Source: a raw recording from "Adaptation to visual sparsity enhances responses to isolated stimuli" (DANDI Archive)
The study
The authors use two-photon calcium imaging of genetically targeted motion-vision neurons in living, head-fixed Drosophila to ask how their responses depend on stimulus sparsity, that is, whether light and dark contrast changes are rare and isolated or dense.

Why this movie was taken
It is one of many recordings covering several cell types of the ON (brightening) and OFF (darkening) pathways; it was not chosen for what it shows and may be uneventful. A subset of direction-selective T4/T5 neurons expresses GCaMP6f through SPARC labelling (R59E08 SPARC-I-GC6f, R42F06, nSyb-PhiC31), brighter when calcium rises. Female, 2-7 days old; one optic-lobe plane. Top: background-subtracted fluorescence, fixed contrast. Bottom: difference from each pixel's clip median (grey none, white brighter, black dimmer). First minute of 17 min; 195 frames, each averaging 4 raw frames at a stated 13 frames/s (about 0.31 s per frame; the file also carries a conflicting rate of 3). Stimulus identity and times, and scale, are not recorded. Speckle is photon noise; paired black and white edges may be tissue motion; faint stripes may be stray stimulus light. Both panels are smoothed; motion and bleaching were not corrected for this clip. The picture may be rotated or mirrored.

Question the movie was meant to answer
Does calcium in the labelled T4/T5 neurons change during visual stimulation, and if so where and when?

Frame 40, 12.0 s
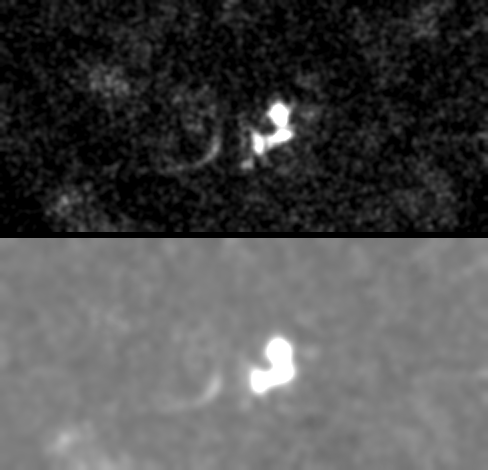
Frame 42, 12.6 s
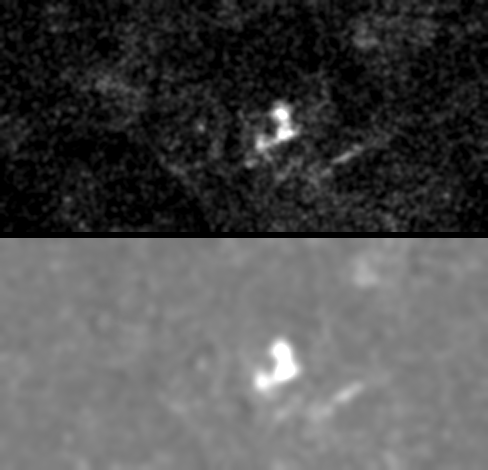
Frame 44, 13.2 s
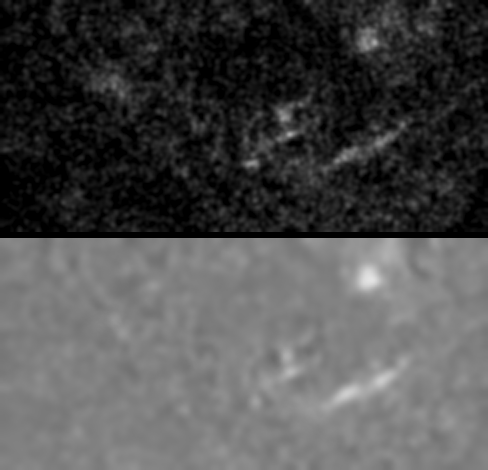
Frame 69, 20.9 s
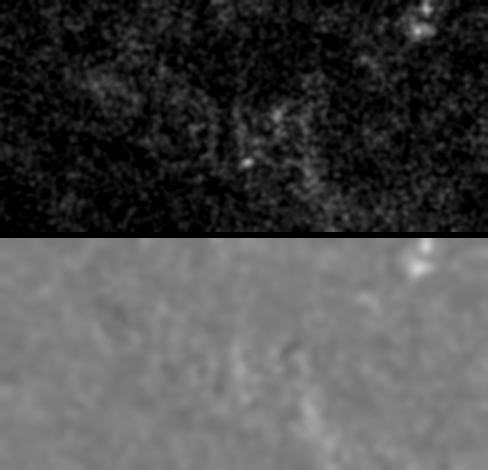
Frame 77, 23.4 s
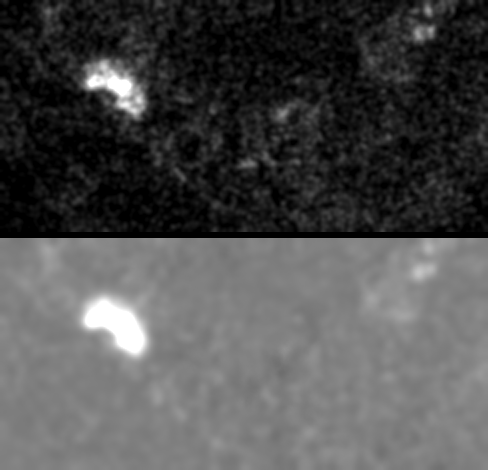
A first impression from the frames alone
Activity sweeps across the field in spatial order at a similar pace in the first brightening and first darkening. Seen: from 11.1 to 13.8 s the peaks run ring at the second arbor's patch (11.1), lobed cluster (11.4), arc (11.7), first arbor (12.0), oblique streak (12.6), nearer distant focus (12.9), farthest focus (13.8), nearly monotonic across the field. From 22.8 to 25.5 s different shapes follow the same order: edge process (22.8), second arbor crescent (23.4), outer branches beside the compact spot (24.0), middle branches (24.3), rod and far cluster (24.6), T-shaped process and far-edge patch (25.5). By eye, each sweep crosses about two-thirds of the field in roughly 2.7 s. Known: the optic lobe is retinotopic. Inference: a bright edge and a dark edge moving the same way at the same speed could both drive this wave in one plane. The notes describe staggering but not a shared spatial order or pace. Caveat: the events were chosen by eye, and the 7.7 and 10.5 s responses do not fit.

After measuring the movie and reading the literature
Moving light and dark edges sweep motion neurons
In a fly's motion-detecting neurons, activity crosses the imaged plane in order during the first darkening and, less certainly, during the first brightening, and the order turns round in the next brightening, as expected if edges drift across a screen in front of neurons laid out as a map of visual space.

T4 and T5 neurons report moving brightening and moving darkening, each over a small patch of visual space. An edge drifting across a screen should therefore light labelled neurons in turn. The first reader saw such an order twice.

What fails comes first. If every response in each luminance epoch counts and each connected structure counts once, neither epoch shows a significant order (ON1 rho 0.23, OFF1 rho 0.48). In the reader's chosen windows the darkening holds (8 structures, rho 0.94, p 0.001) and the brightening does not reach significance (7 structures, rho 0.70, p 0.095). Finer pieces give strong fits in both, 69 px/s [55-85] and 75 px/s [54-95], but several pieces belong to one neuron. The 14 named structures do peak at about the stated times. At 23 shared tiles, with nothing chosen by response time, the two epochs agree modestly (rho 0.48, p 0.024). So the shared order is partly confirmed; a shared pace is compatible with the data, not demonstrated.

The stimulus log is missing, but photon noise from stray light rises from about 7.3 s, falls from about 20-21 s, rises from about 31.5 s and falls from about 44 s. The changes last seconds, as an edge crossing a screen would give.

The most telling result is reversal. The next brightening runs the other way (11 structures, rho -0.71, p 0.021, though weaker at two other thresholds). Tile times in the first and second darkenings are opposed (16 tiles, rho -0.78, p 0.001), which fixed delays per cell cannot produce. A second fly reverses in its second brightening (9 structures, rho -0.79, p 0.017), and this survives removal of its blanked frames; its first brightening does not, and its first darkening then cannot be tested. Some comparisons do not reverse: ON1 against ON2 in either fly. In a third fly 3 of 6 windows show order. Patterns recur near 49 s in two flies, so early responses outside the sweep look stimulus-driven too.

Averaging four raw frames coarsens timing to 0.31 s and cannot create order; the excerpt matters more, since it holds about one repeat of the stimulus set.

The likeliest cause is drifting edges over a retinotopic array, which is inferred, not observed. Published work already maps T4/T5 receptive fields and tuning with moving ON and OFF edges, one laboratory starts every T4/T5 recording with them, and anatomy explains a common order in the lobula plate. The source paper could not be read. The pattern is ordinary for this preparation.

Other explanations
1. Moving edges, but ON1 and OFF1 differ in direction or speed, or the image slope depends on which sparse cells and fibres are in the plane (about 0.3). For: 40 degree difference in fitted direction, weak ON1. Against: shared tiles agree, 0.48 and 0.71, in two flies.
2. ON1 order is selection among a few structures with scattered times, while OFF1 is real (about 0.2, overlaps rival 1). For: p about 0.1 even in the chosen window. Against: shared-tile agreement with OFF1.
3. Full-field luminance change with fixed delays per cell (about 0.05). For: luminance does change. Against: OFF1 against OFF2 tile times are reversed here, rho -0.78, same polarity; fixed delays would give a positive value.
4. Spontaneous wave (about 0.02). Against: timing with luminance, recurrence near 49 s, reversal.
5. Tissue motion, stray light or frame averaging (under 0.01 here). Shifts are small and active shapes are distinct neurites. In rec_16123670 blanked frames do affect the ON1 and OFF1 tests.

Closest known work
Nearest, PMC8769539 (opened passages): GCaMP6f in T4/T5 axon terminals, ON and OFF edges in eight directions, receptive field centres, T4/T5 stated to be retinotopically organised. Same: cells, indicator, presumed stimulus, spatial map. Differs: tuning maps, not peak-time order across one plane of sparsely labelled cells. What is left as new here is only that descriptive order in two raw minutes; no new biology.
PMC13211874 (opened): T4/T5 recordings always start with ON and OFF edges in four directions to select regions; edges at 20 degrees/s. Same protocol as inferred here; other laboratory and question.
PMC6797552 (opened): T4 and T5 projections to the lobula plate keep retinotopic order; medulla to lobula inverts it. Anatomy only.
PMC5047565 (opened): activity maps of T4/T5 terminals for cardinal and diagonal motion; no time order.
PMC12488493 and PMC5737883, opened: T4 retinotopy and preferred directions; T4c/T5c imaging; no sweep.
PMC5582866 (not opened): abstract states T4 responds to moving brightness increments, T5 to decrements.

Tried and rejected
Whole epochs without choosing events: no structure-level order in ON1 or OFF1 here. Exact ramp durations: the two noise measures disagree (ON2 3.6 against 11.8 s; OFF1 9.0 against 3.9 s), so only approximate starts are used. ON1 reversing in ON2: absent at shared tiles in both flies; ON1 against OFF2 is reversed here (-0.80, p 0.009, n=10) but not in the second fly (-0.14, p 0.52). ON3 slope: none. Dropping blanked frames in rec_16123670: ON1 slope vanishes, OFF1 untestable. P values are per test, uncorrected for the number of windows and thresholds tried. Tissue motion as the cause: rejected.

